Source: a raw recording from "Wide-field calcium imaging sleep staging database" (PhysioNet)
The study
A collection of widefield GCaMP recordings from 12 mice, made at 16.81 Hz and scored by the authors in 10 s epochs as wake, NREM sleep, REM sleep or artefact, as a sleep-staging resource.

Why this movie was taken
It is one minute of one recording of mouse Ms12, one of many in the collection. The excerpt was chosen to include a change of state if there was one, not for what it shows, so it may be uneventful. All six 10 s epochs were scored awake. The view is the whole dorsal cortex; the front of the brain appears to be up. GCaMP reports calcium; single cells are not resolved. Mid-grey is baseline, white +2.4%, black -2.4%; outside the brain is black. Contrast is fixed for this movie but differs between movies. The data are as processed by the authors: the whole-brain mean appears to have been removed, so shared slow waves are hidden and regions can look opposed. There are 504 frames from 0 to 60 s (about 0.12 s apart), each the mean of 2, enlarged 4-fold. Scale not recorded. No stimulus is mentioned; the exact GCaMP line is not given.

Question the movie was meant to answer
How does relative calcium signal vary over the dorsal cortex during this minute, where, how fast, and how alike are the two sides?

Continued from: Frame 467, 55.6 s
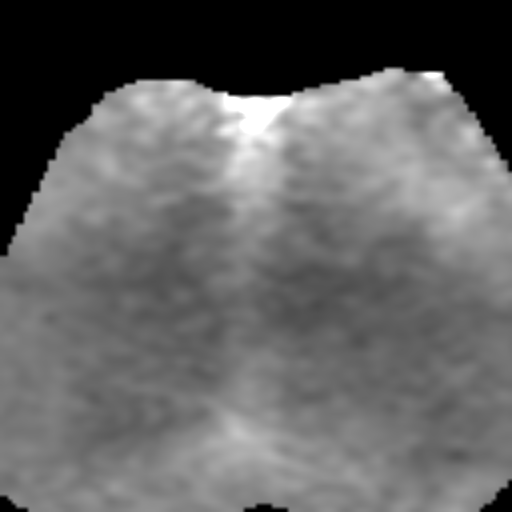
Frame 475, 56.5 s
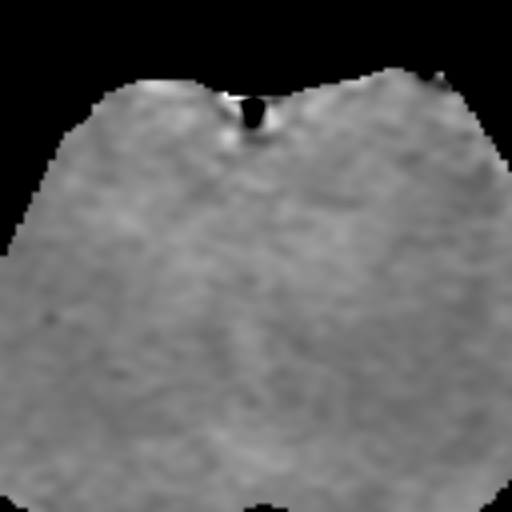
The cortex holds the frontal-dominant balance for roughly another half second, then lets it go quickly. Frontolateral, probably motor, cortex dims on both sides at 55.8 s, recovers together by 56.0 s, then returns to baseline. Medial frontal cortex loses about half of its peak in the first 0.2 s but keeps a raised, fluctuating level throughout, and outlasts the frontolateral rise. The central dip shifts outward on both sides, most clearly on the viewer's right, into probable lateral somatosensory cortex, so medial limb areas recover before their lateral neighbours. The brief joint dip and recovery of the two frontolateral areas suggests a shared drive arriving in volleys, while the persistence of the midline suggests a partly separate source.

Between 56.2 and 56.4 s the frontolateral contrast disappears in both hemispheres, and central cortex swings from about 0.3% below average to slightly above it by 56.5 s. Such an overshoot suggests that renewed central firing, not just GCaMP decay in frontal areas, closed the gap, although mean removal makes some of the swing reciprocal.

The branching posterior lines vanish by 55.7 s while a diffuse patch remains, favouring brief motion for the lines and possible retrosplenial activity for the patch.

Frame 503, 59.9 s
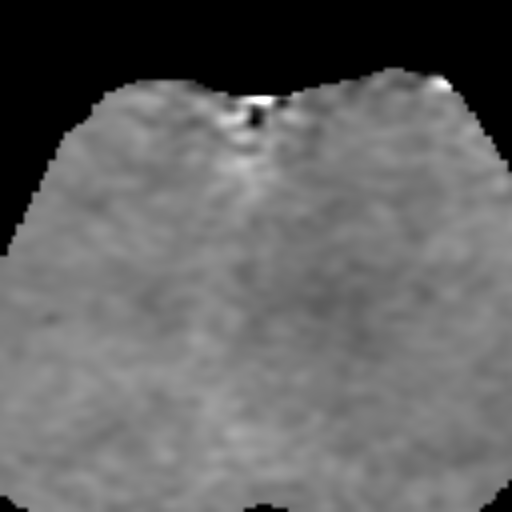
The midline areas stay raised together through the final three seconds while the frontal areas beside them come and go. Medial frontal, probably secondary motor or cingulate, cortex and a posterior midline patch, probably retrosplenial, remain roughly 0.5 to 1.2% above average, strengthening at 57.1, 58.1 and 59.3 s. Frontolateral motor cortex is below average at 57.1 to 57.4 s, rises on both sides by 57.9 to 58.3 s after paired dips in central sensorimotor cortex, and is below average again at 59.3 s. Medial and lateral frontal areas thus follow different courses, which supports distinct drives; the shared front-back timing favours connected neurons, although motion or blood-volume change along the sinus remains possible, and the sustained part suits slow blood-volume change too.

The minute ends lopsided, with central cortex on the viewer's right low from about 59.5 s. Across this awake minute, relative activity recurred in a few mostly bilateral patterns, changing within tenths of a second to seconds: matching central areas rose and fell together with no net lag (correlation 0.73), as did matching frontolateral areas (0.76), with a variable one-sided bias. Behaviour and the removed mean would be needed to identify their causes.

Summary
Awake cortex engages groups of linked areas. Firing lets calcium into neurons and GCaMP pools it; in other work, callosal fibres and shared thalamic and neuromodulatory input keep matching areas of the hemispheres in step. Because the shared signal appears to have been removed, only relative activity shows here.

The cortex opened with weak paired central patches, probably medial sensorimotor cortex, which re-formed at 6.9 s. At about 3 s probable somatosensory cortex rose as frontolateral, probably motor, cortex fell; weaker versions followed near 8.9 and 18.8 s, and the strongest, at 29.7 s, faded by 30.3 s. The reverse balance, with central cortex low and frontal or midline areas raised, came at 31.7, 38.3, 46 and 53.6 s and most strongly at 55.6 s. Frontolateral cortex rose on both sides at 26, 28.7 and 41.4 s. A lateral, probably whisker or face, area flared briefly on the viewer's right at 11.6, 29.0, 33.9, 37.7 and 40.0 s and in three pulses from 42.3 to 43.2 s. Midline areas were low from about 20 to 29 s and raised from 53 s to the end. Shared drive, perhaps linked to movement or arousal, probably selected these patterns, but behaviour was not shown.

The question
Relative signal varied mainly in central sensorimotor, frontolateral and midline cortex. Strong changes took roughly 0.1 to 1 s; the midline also drifted over many seconds. The sides were alike in place and timing: central areas correlated at 0.73 and frontolateral areas at 0.76, with no net lag, and similarly with the two bursts left out. Across sites, correlation with the mirror point was about 0.61, against 0.07 for the opposite hemisphere as a whole. Strength was less alike: the foci at 3.6 and 9.8 s favoured the viewer's left, and lateral flares the right. Lateral bias is hard to interpret, because far-lateral cortex on the left fluctuated only about half as much as on the right in all four recordings of this mouse that were compared, so expression or viewing angle may contribute. Mean removal hides shared waves and may exaggerate front-to-back opposition, while midline motion or blood obscures medial areas. All epochs were scored awake, so states cannot be compared.

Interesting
First, medial and lateral frontal areas separated: medial cortex led at 40.4 s, handed over to frontolateral cortex at 41.4 s, and stayed raised with the posterior midline from 57 to 60 s while frontolateral cortex rose and fell. Medial frontal and posterior midline signals tracked each other (correlation 0.79). Separate motor and cingulate-retrosplenial networks could explain this. I am fairly sure they separate, less sure why, since blood along the sinus could also link front and back. Clustering recordings without mean removal, alongside face and limb video, would test it.

Second, the central burst at 29.7 s crept outward as it faded, its centres ending roughly a fifth further from the midline, and the focus near 3.6 s slipped outward slightly too. Medial limb areas may be recruited and released before lateral ones. Confidence is low to moderate, from two events. Faster imaging and averaging many movement-aligned bursts would test it.

Third, the midline flash at 29.8 s lost about two-thirds of its brightness within 0.12 s at the front and centre while neighbouring cortex faded over about 0.4 s, but its posterior part decayed slowly. In another awake minute of this mouse a similar layout stayed bright for about 4 s, so it is not always a momentary jolt. Brain or vessel movement, or vessel contraction as seen over anterior cingulate cortex at locomotion onset in other mice (PMC12119086), probably mixes with neuronal activity. Calcium-independent fluorescence, reflectance imaging and motion tracking would test it.

